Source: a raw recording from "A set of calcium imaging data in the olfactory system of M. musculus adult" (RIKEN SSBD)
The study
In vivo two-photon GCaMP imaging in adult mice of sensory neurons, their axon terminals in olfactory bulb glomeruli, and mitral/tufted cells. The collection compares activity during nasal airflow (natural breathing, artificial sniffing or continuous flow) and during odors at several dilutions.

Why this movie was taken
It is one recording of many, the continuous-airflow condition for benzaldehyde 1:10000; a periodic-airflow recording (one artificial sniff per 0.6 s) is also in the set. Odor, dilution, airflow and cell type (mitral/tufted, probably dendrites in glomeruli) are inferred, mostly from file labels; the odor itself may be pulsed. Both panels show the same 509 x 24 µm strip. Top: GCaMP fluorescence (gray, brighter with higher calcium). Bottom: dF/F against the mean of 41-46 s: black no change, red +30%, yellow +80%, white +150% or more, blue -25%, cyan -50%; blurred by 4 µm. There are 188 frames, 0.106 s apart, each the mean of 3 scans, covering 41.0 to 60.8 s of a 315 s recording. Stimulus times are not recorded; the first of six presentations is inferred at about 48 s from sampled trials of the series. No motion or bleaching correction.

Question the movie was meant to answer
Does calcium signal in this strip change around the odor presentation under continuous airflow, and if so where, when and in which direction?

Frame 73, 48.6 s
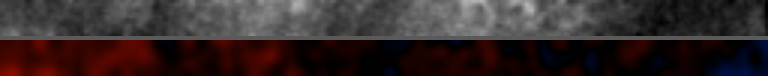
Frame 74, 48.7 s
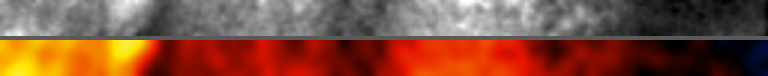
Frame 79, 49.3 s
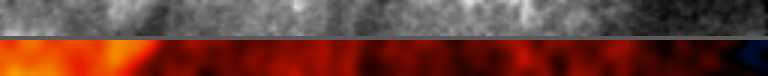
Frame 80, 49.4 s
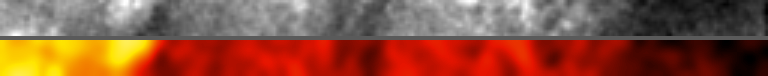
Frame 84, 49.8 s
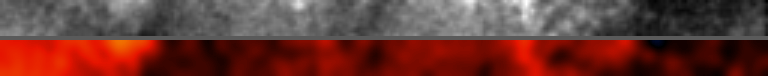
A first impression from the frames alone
Odor-timed response splits into two synchronous bursts about 0.64 s apart under nominally steady airflow, with no third. Seen: all three glomeruli rise steeply at 48.7 s, fall, and restart within one frame of each other at 49.4 s. No third burst comes near 50.1 s. Before the odor no clear 0.6 s swing is shared by these territories. Known: airflow pulses can pace mitral/tufted cells, and periglomerular GABA can truncate their bursts. Inference: a shared second volley fits a pulsed odor, one breath-like transient, an ON and OFF pair at the odor valve, or bulb-wide recovery from inhibition. The interval is close to the 0.6 s artificial sniff of the companion recording. If the airflow was truly continuous, a two-cycle response generated by the circuit would be notable.

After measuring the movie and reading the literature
Smell response splits into two bursts
In one recording under nominally steady airflow, a smell made patches of a mouse's olfactory bulb light up twice about 0.6 s apart; the smell having arrived in two puffs is the likeliest cause, but its delivery was not recorded.

The test that would settle the cause, comparing the bursts with odor-valve, concentration and nasal-pressure traces, could not be run. Nor could the other five presentations, blank odor or sensory axons be examined.

What is seen: in one presentation, all three named glomeruli and 29 of 32 strip segments brighten at about 48.7 s, dip near 49.25 s and brighten again to about 49.5 s. The pooled interval is 0.640 s, with glomerulus-level estimates of 0.56-0.68 s depending on the measure. No clear third burst follows. Noise on a single smooth plateau rarely gave such dips (at most 35 of 5000 simulated runs), and movement and repeated frames do not explain them. Averaging three scans limits timing to about one frame, and blur or out-of-focus light may overstate synchrony, but neither would create the dip. Outside the response the continuous movie has no 0.6 s rhythm, by lock-in and by autocorrelation, which detects it strongly in the periodic movie.

What is inferred: two odor pulses under constant airflow, about 70% likely. The record allows it. The same strip under one sniff per 0.6 s also shows two main bursts, 0.624 s apart, and the traces overlay at r = 0.95-0.98 after a 0.13-0.18 s shift. That match is weaker evidence than it first looks, because sniffs could themselves split one odor pulse in the periodic movie. Other measurements do not fit perfectly: both intervals are slightly above 0.600 s, height ratios correlate only at 0.67 across segments, and the periodic end glomerulus has a small third bump that the continuous movie lacks.

Airflow that was not steady during the odor is the main rival (about 14%); the lack of rhythm elsewhere does not exclude modulation visible only with odor. A rhythm made by the bulb is about 7-8%: nothing like it occurs at rest, but an odor-driven rhythm need not. ON plus OFF responses are disfavoured because the two bursts share one spatial pattern (r = 0.98), a fact that does not discriminate among the other explanations.

The nearest paper opened, PMC9145232, shows mouse mitral/tufted cells following odor pulses at 2 and 20 Hz with flow held constant. PMC3027679 reports no slow bulbar rhythm under continuous clean airflow in rats. If the odor was pulsed, nothing new remains. The likely source paper, Iwata and colleagues 2017, was seen only as a citation, so whether it plots this recording or states the pulse protocol is unverified.

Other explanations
Airflow not truly steady during the odor (residual sniff modulation, breath or valve pressure transient): about 0.14. For: shared by all territories, limited to the odor. Against: no 0.6 s swing outside the odor. Weak airflow modulation could be visible only when odor is present, so this is not excluded.
Circuit-generated two-cycle response to one steady pulse: about 0.08. For: common restart; undershoot of about -0.1 in the second glomerulus afterwards. Against: no such rhythm or shared activity at rest, although an odor-driven rhythm need not appear at rest; the interval would match the companion's sniff interval by chance.
ON plus OFF responses: about 0.05. For: two bursts and no third, the interval could equal pulse length. Against: burst 1 and 2 patterns match, r = 0.98.
Artefact of movement, splice, noise or display: about 0.03. Against: shifts at most 0.5 displayed pixel, no duplicate frames, single-plateau simulations.

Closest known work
Nearest opened: PMC9145232 (passages). Mouse mitral/tufted cells couple to odor pulses at 2 and 20 Hz with valves keeping flow constant. Same: repeated responses to repeated pulses near this rate (0.64 s is about 1.6 Hz). Differs: electrophysiology, breathing mice, recorded stimuli. If the odor was pulsed here, nothing new is left beyond an imaging example; if not, the two-cycle response would be left, untested.
PMC3027679 (passages opened): continuous deodorised airflow gave no slow bulbar field rhythm in rats. Same: no slow rhythm without odor. Differs: species, method, no odor in that test.
PMC8127944 (passages opened): glomerular mitral/tufted calcium follows odor plumes. Differs: wide-field, awake, natural plumes.
PMC13116878 (passages opened): airflow drives sensory axons in about half of glomeruli. Differs: cell type.
PMC8059884 (passages opened): glutamate input dynamics onto mitral/tufted dendrites; used for citation of Iwata 2017.
PMC6597857 (abstract only): calcium dynamics after artificial inhalation.

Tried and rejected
Leaked sniff rhythm outside the odor: looked for by periodogram, lock-in and autocorrelation; not found in the continuous movie, while periodogram and autocorrelation find it in the periodic one. Third burst: none clear; the automatic test was insensitive to the small bump in the periodic movie. Movement, duplicates and noise on a single plateau rejected. Gray-panel dF/F is inflated by the display offset and was not used. Phase of bursts against the real stimulus clock: not testable.
Raw-data handling: a fixed 41-46 s baseline cannot add a dip. Averaging three scans smooths over 0.106 s and limits timing to about a frame; it cannot make a dip several frames wide, though it could alias heartbeat-rate signals weakly. The 4 µm blur and out-of-focus light spread signal between segments and can overstate synchrony. The excerpt holds one of six presentations, so reliability is unknown.

